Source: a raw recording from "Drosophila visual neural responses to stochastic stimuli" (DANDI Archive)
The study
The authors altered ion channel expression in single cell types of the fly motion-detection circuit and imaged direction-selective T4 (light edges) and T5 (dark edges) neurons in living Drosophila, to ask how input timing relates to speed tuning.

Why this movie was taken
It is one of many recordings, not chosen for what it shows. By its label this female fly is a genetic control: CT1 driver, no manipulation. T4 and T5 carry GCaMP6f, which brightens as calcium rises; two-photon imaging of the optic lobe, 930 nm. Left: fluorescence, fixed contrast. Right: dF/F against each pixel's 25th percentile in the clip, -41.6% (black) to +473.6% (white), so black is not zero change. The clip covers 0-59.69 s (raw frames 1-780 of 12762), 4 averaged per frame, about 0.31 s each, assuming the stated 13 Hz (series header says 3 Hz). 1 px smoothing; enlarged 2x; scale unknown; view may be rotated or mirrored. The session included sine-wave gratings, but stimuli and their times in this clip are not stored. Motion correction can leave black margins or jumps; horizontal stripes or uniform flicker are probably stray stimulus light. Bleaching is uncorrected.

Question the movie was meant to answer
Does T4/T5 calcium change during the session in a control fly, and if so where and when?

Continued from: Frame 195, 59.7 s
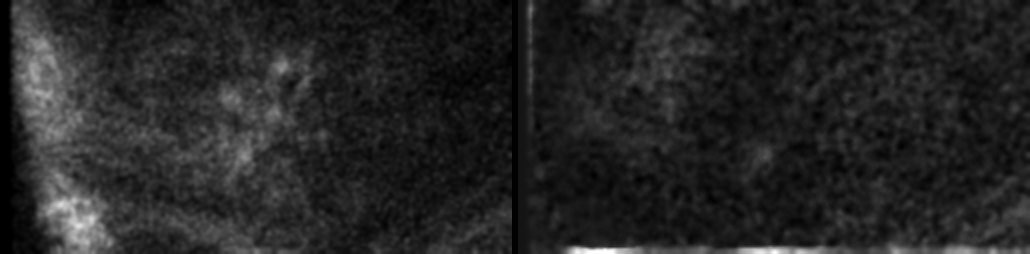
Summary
T4 and T5 neurons compare differently timed inputs from neighbouring columns and, from other work, respond selectively to the direction of light or dark edges. CT1 contributes local inhibition and is unmanipulated here. GCaMP6f reports the resulting calcium in T4/T5.

The first seconds mostly fit the brain settling into a different focal plane. From 8.3 s a marginal strip and the corner of a dense band brighten together, as they do again near 57 s. Four short sweeps cross two parallel strips between the central mesh and the margin, recruiting neighbouring groups in turn, each quiet within about a second. Those at 11.7-13.2 s and, more weakly, 24.0-25.2 s run outward and are strongest in one strip; those at 32.6-34.5 s and 44.9-46.8 s run inward and are strongest in the other. The dense band brightens around each sweep by roughly half or more but fades over seconds, so its calcium is harder to separate from movement, as at the 23.4 s lurch. Between sweeps these strips are largely quiet.

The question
Yes, in part of the field. Calcium very probably changes, most convincingly in T4/T5 processes between the mesh and the margin. The best evidence is at 11.7-12.9 s (the 12.0 s frame shows active puncta), 32.9-34.2 s and 45.2-46.5 s, when groups rose and decayed in order, reaching about 300-350% dF/F, while the mesh moved little (slightly more in the last); 24.0-25.2 s is weaker, near 220%. The quiet state appears at 30.5 s. Five other recordings of the dataset, controls and manipulated flies, show activity in the same time windows, so the drive is probably a shared visual stimulus, although its identity is not stored. Changes in the dense band, the mesh-edge spots (43.4 s) and the marginal strip (9.2 and 58.8 s) may include calcium but remain mixed with movement and focus. The movie cannot assign responses to T4 or T5, or test CT1's role or speed tuning. It covers only the first minute of the session.

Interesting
1. Reversing the sweep swapped the stronger strip: dF/F peaked near 320% in one strip and 70% or less in its neighbour for the first outward sweep, but 350% in the neighbour and about 100% in the first strip for the first inward one. Both strips carried the inward sweep the same way, which fits adjacent lobula plate layers sharing one visual map and preferring opposite directions (PMC8769539). Fairly confident of the swap, moderately of the layers. Test: map preferred direction and layer with gratings in the full recording.

2. The dim background brightened by a small, nearly uniform amount with the first and third sweeps and darkened with the second and fourth, as it did at about the same times in other recordings. It is probably stray screen light, so these sweeps may be light edges then dark edges, driving T4 and then T5. Low to moderate confidence. Test: align the stimulus log, or label T4 alone.

3. The dense band's parts peaked in one order near 12 s (far end, middle, corner) and in the reverse order at 34-35 s, yet faded over seconds. Its overlapping processes may take part in the sweeps and recover at different times, or the plane may tilt. Low to moderate confidence. Test: volumetric imaging with a calcium-insensitive red marker.

4. The brain shifted slightly around all four sweeps, most at 23.4 s. The fly may move in response to the stimulus, or movement may alter visual activity or merely focus. Low confidence. Test: film the legs and body during imaging, compare trials with and without movement, and include darkness.

